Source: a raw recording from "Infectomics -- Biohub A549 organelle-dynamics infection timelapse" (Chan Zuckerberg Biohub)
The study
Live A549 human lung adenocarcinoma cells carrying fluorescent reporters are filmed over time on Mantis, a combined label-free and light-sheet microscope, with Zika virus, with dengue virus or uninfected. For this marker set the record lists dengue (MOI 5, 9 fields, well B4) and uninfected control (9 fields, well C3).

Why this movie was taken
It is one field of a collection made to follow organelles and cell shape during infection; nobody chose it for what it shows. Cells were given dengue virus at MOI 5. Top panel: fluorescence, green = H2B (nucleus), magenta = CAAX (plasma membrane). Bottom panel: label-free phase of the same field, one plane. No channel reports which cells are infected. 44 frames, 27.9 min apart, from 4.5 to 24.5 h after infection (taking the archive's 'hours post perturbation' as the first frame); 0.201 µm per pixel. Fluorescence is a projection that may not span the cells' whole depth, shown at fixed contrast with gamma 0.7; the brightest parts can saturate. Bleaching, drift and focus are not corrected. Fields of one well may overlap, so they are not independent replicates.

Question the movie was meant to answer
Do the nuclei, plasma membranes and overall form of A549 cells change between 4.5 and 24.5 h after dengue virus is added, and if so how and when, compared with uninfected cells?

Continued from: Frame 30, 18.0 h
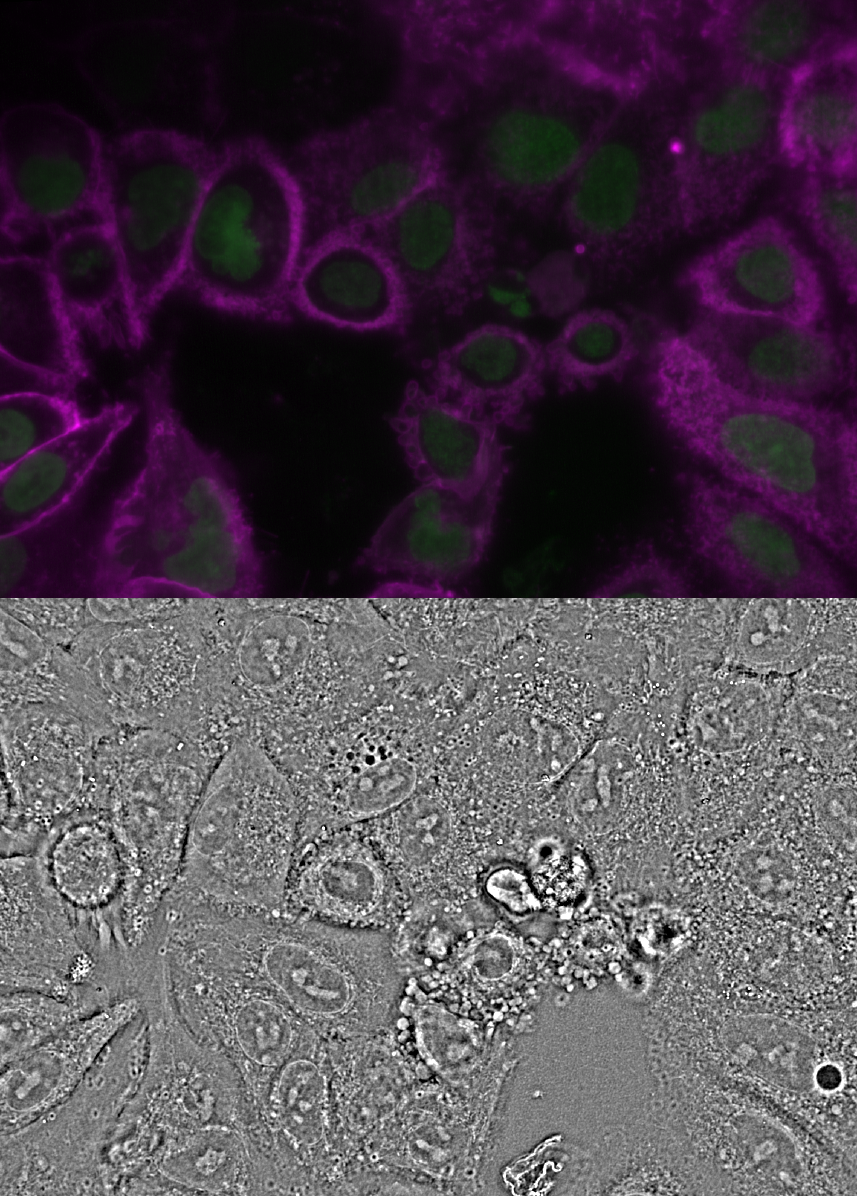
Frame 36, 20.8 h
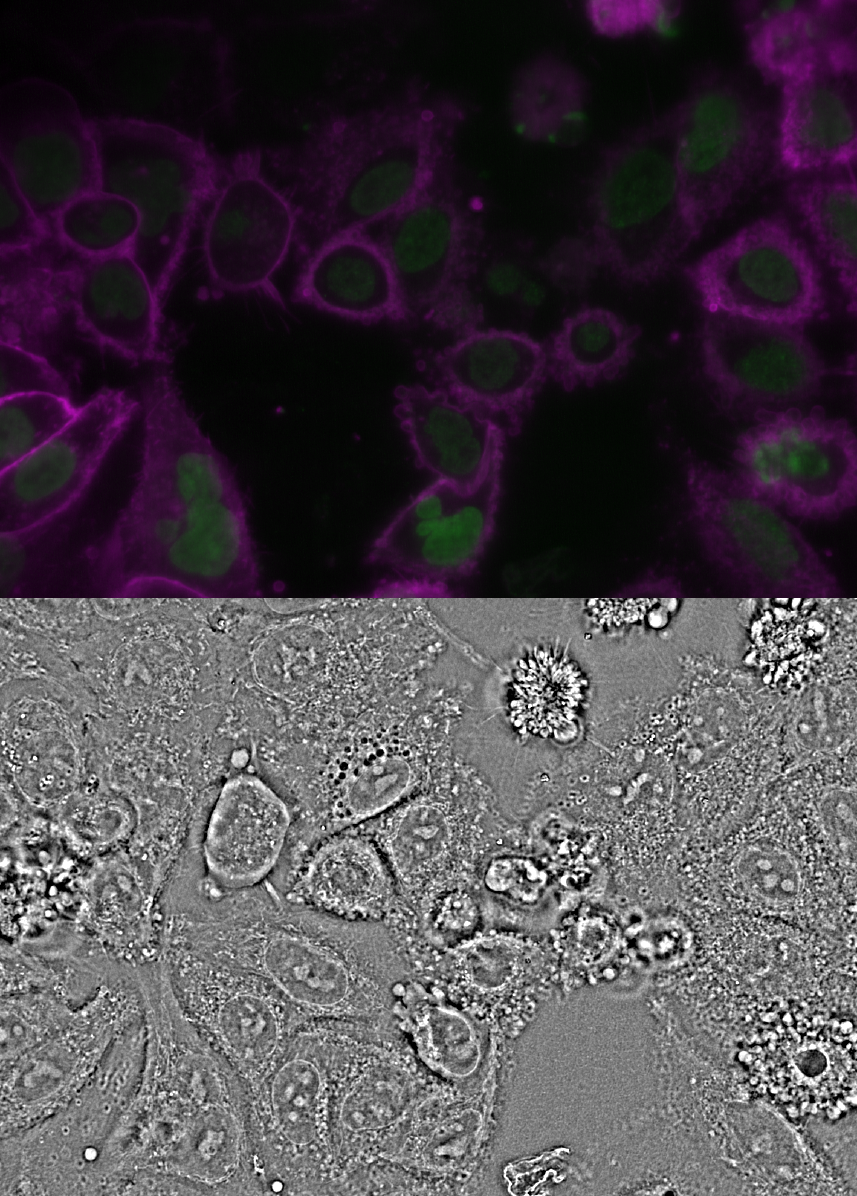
Cell death now becomes a cluster of events rather than a single loss. At least five cells contract into blebbing spheres: one at the left edge and one in the upper centre by 18.9 h, one at the upper right by 19.4 h, another at the top by 19.8 h, and the large cell at the right of the gap by 20.8 h. The upper-centre and right-hand cells were spread with smooth nuclei one frame earlier, so collapse takes under about 28 min, and H2B then appears as clumps or fragments. This fits actomyosin-driven apoptotic blebbing, and the withdrawal opens a new gap. Dengue-triggered apoptosis is plausible at this stage, but light stress or culture loss needs the control fields to exclude.

The left-hand mitotic cell divided by 18.5 h, and both daughters now have smooth nuclei, so survivors still cycle. The neighbouring polygonal cell gradually retracts to a smooth oval, its H2B reduced to a faint patch; mitotic rounding and early death both remain possible.

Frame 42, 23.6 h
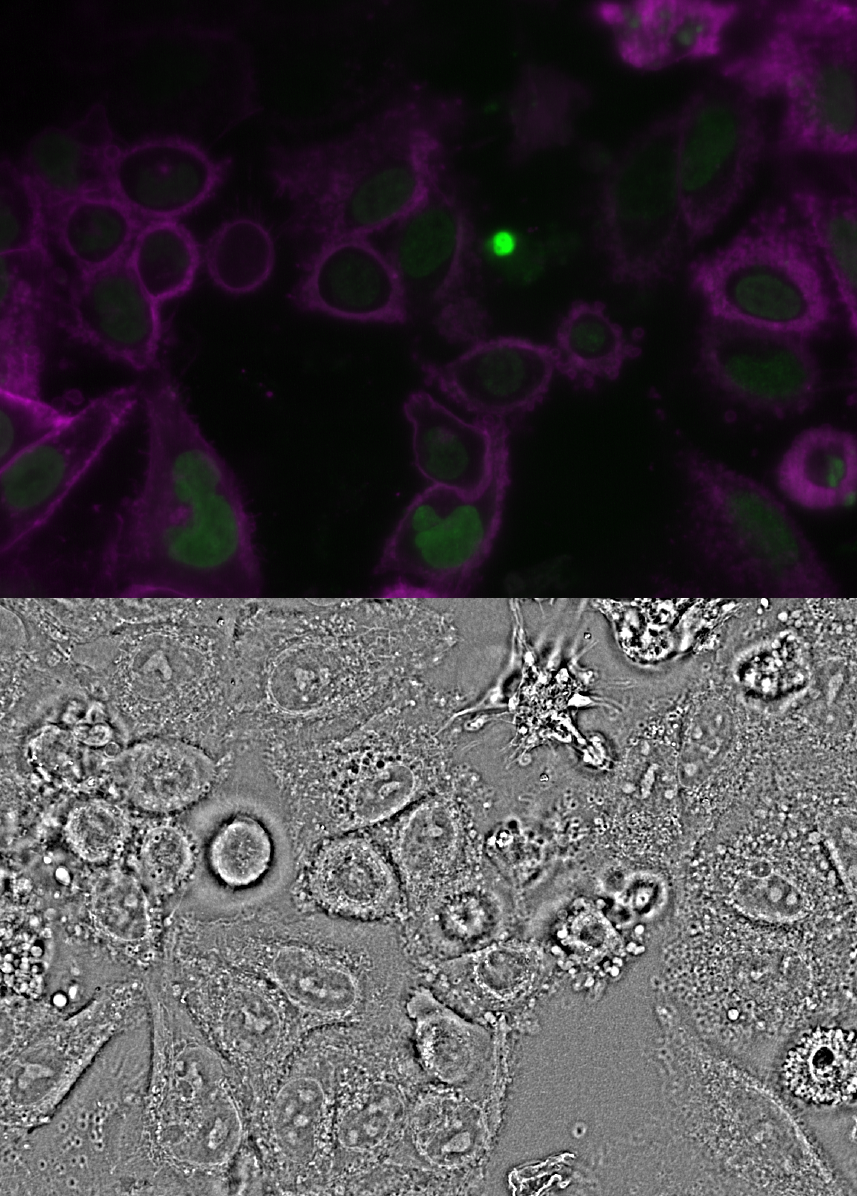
Dying cells now move from blebbing to corpse breakdown, while survivors still divide. At the older death site, the refractile body collapses by 21.7 h as its H2B reappears as a compact, intense sphere about 4–5 µm across that persists. This suggests pyknotic chromatin after secondary necrosis, though movement into focus could add brightness. The blebbing cell by the upper gap becomes a spiky remnant from 22.2 h as its H2B fades; the large right-hand cell loses most of its broad blebs and shrinks around peripheral H2B fragments.

At the upper left, a broad cell with a lobed nucleus completes mitosis. By 21.7 h it has rounded on retraction fibres with its H2B in condensed clumps; by 22.6 h two compact H2B masses lie apart, each in its own CAAX-bounded body. At 23.1–23.6 h both daughters have re-formed folded, concave nuclei but remain rounded. So mitotic entry, chromosome separation and exit still work in this cell about 22 h after virus was added. Its neighbour contracts and blebs by 23.6 h, probably another death.

The oval cell shrinks to a smooth, detached-looking sphere with almost no H2B. Without division over nearly three hours, ordinary mitosis is less likely; arrest or non-blebbing death remains possible. Dengue remains a plausible, unproven cause of these losses.

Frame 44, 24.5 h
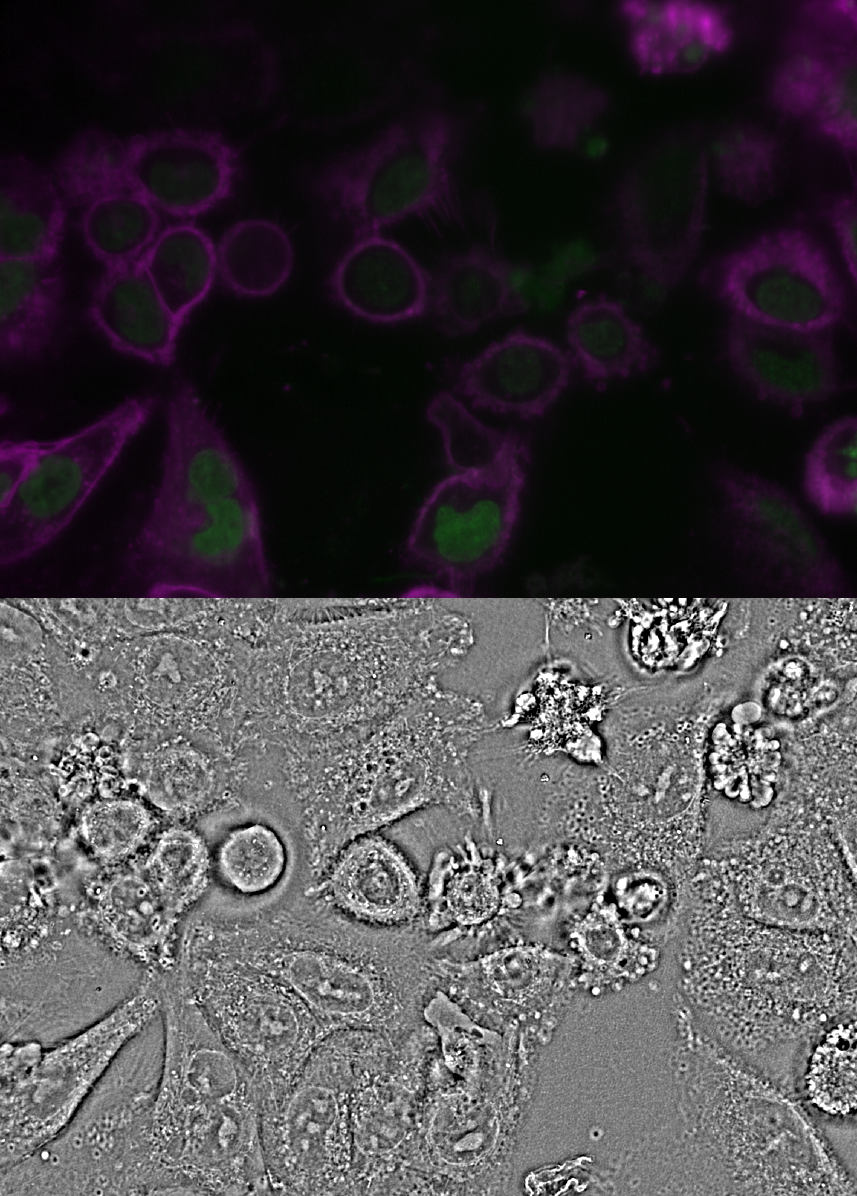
Death continues to the end of the movie, and it spreads through separate, abrupt collapses rather than a gradual change shared by all cells. Two more cells, both spread with smooth nuclei at 24.0 h, have contracted by 24.5 h. The central one is now a spiky, blebbing body with faint H2B and thin fibres where it had adhered, and the upper-right one is a lobulated mass. Both fit apoptotic contraction. The small cell above the kidney-shaped nucleus is probably dying too: its H2B nucleus has shrunk to a small round body at 24.0 h, and by 24.5 h its CAAX outline buckles and narrows around no visible H2B, though the nucleus may have left the imaged depth.

The older corpse's intense H2B sphere disappears after 24.0 h, probably by detachment or moving out of depth. The upper spiky remnant draws in its arms. The smooth sphere still neither divides nor blebs.

Many survivors keep spread shapes and ordinary nuclei, so the main late change here is clustered cell loss. Its timing is compatible with dengue cytotoxicity, but infection status is unknown and uninfected fields must show whether the loss exceeds background.

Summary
A549 cells form an adherent sheet that turns over by division and death. At 4.5 h they are spread, with CAAX-marked borders, clear nucleoli and some nuclei already lobed. Cells repeatedly detach into spheres, condense H2B-marked chromatin, divide and re-spread, often within about an hour. Divisions run from about 5 h to 18.5 h, with another at 21.7–22.6 h, so the cell cycle is not blocked in every cell. The first apparent apoptosis is visible at 13.8 h: a nucleus collapses, the cell blebs and its chromatin condenses, and a smaller neighbour is probably lost with it. At least five more cells collapse between about 18.5 and 20.8 h, some in under 28 min, and further losses continue to 24.5 h, opening gaps in the sheet. Some cells beside the gaps are compact with smooth CAAX outlines by 8.2–12.4 h, yet keep ordinary nuclei. Early dimming of H2B is bleaching, since uninfected fields dim equally; late loss of CAAX signal here also reflects lost cells.

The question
Cell form does change: from about 18.5 h, individual cells abruptly contract, bleb and fragment their chromatin, while CAAX borders are lost as they detach (20.8 and 24.5 h, against 4.5 and 12.4 h). Most surviving nuclei keep smooth or pre-existing lobed shapes, so no shared nuclear or membrane change precedes death. The comparison favours an effect of the dengue condition. Two other fields of this dengue well also gain blebbing corpses, from about 15–17 h and 17–19 h. Three uninfected fields, sampled about every two hours, keep dividing and gain no comparable cluster, though one holds a persistently blebbing pair. The refractile, strongly textured share of the phase image, a rough index of rounded and dying cells, rises from about 0.2–1.2% to 6–11% in the three dengue fields, against 0–1.2% to 0.5–2.8% in the three uninfected ones. Light exposure and ordinary culture loss alone are therefore unlikely to explain the cluster. In other work, dengue-infected A549 cells show ER-stress signalling, including phosphorylated eIF2α, by 24 h [PMC2045667], one possible route to apoptosis. The limits are that each condition is one well, confluence differs between fields and no marker shows which cells are infected, so no single death here can be assigned to dengue.

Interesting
1. Two reporter-poor cells in the CAAX-dark area both divide, and no corpse appears among the spread cells there by 24.5 h, while many dying cells carry reporter. Uninfected reporter-bearing cells under the same imaging rarely die, so reporter or light alone is not enough; they might sensitise cells to infection, or these cells may simply have escaped it. Confidence is high for the divisions and survival of the patch, moderate for each daughter's identity, low for the cause. Score survival against reporter level, light dose and a viral antigen.

2. One polygonal cell retracts over hours (20.8 h) into a smooth sphere with almost no H2B signal (24.5 h), without blebbing or dividing. Its H2B fades progressively from 18 h without condensing, which fits a nucleus lifting out of the imaged depth, arrest or a non-apoptotic death. Confidence in a distinct course is moderate, in mechanism low. Add a caspase reporter, a membrane-integrity dye and full-depth imaging.

3. Sisters from the 6.4 h division diverge: one spreads, while the other stays small and round, apparently through 24.5 h. At 10.1–13.3 h the small one's nucleus moves into a lobe beside the neighbour and returns, so crowding against or into that cell may contribute, as may unequal inheritance of adhesion or cytoplasm. Confidence in the difference is fairly high, in the cause low. Track many sister pairs with a focal-adhesion marker and cell-volume measurements.

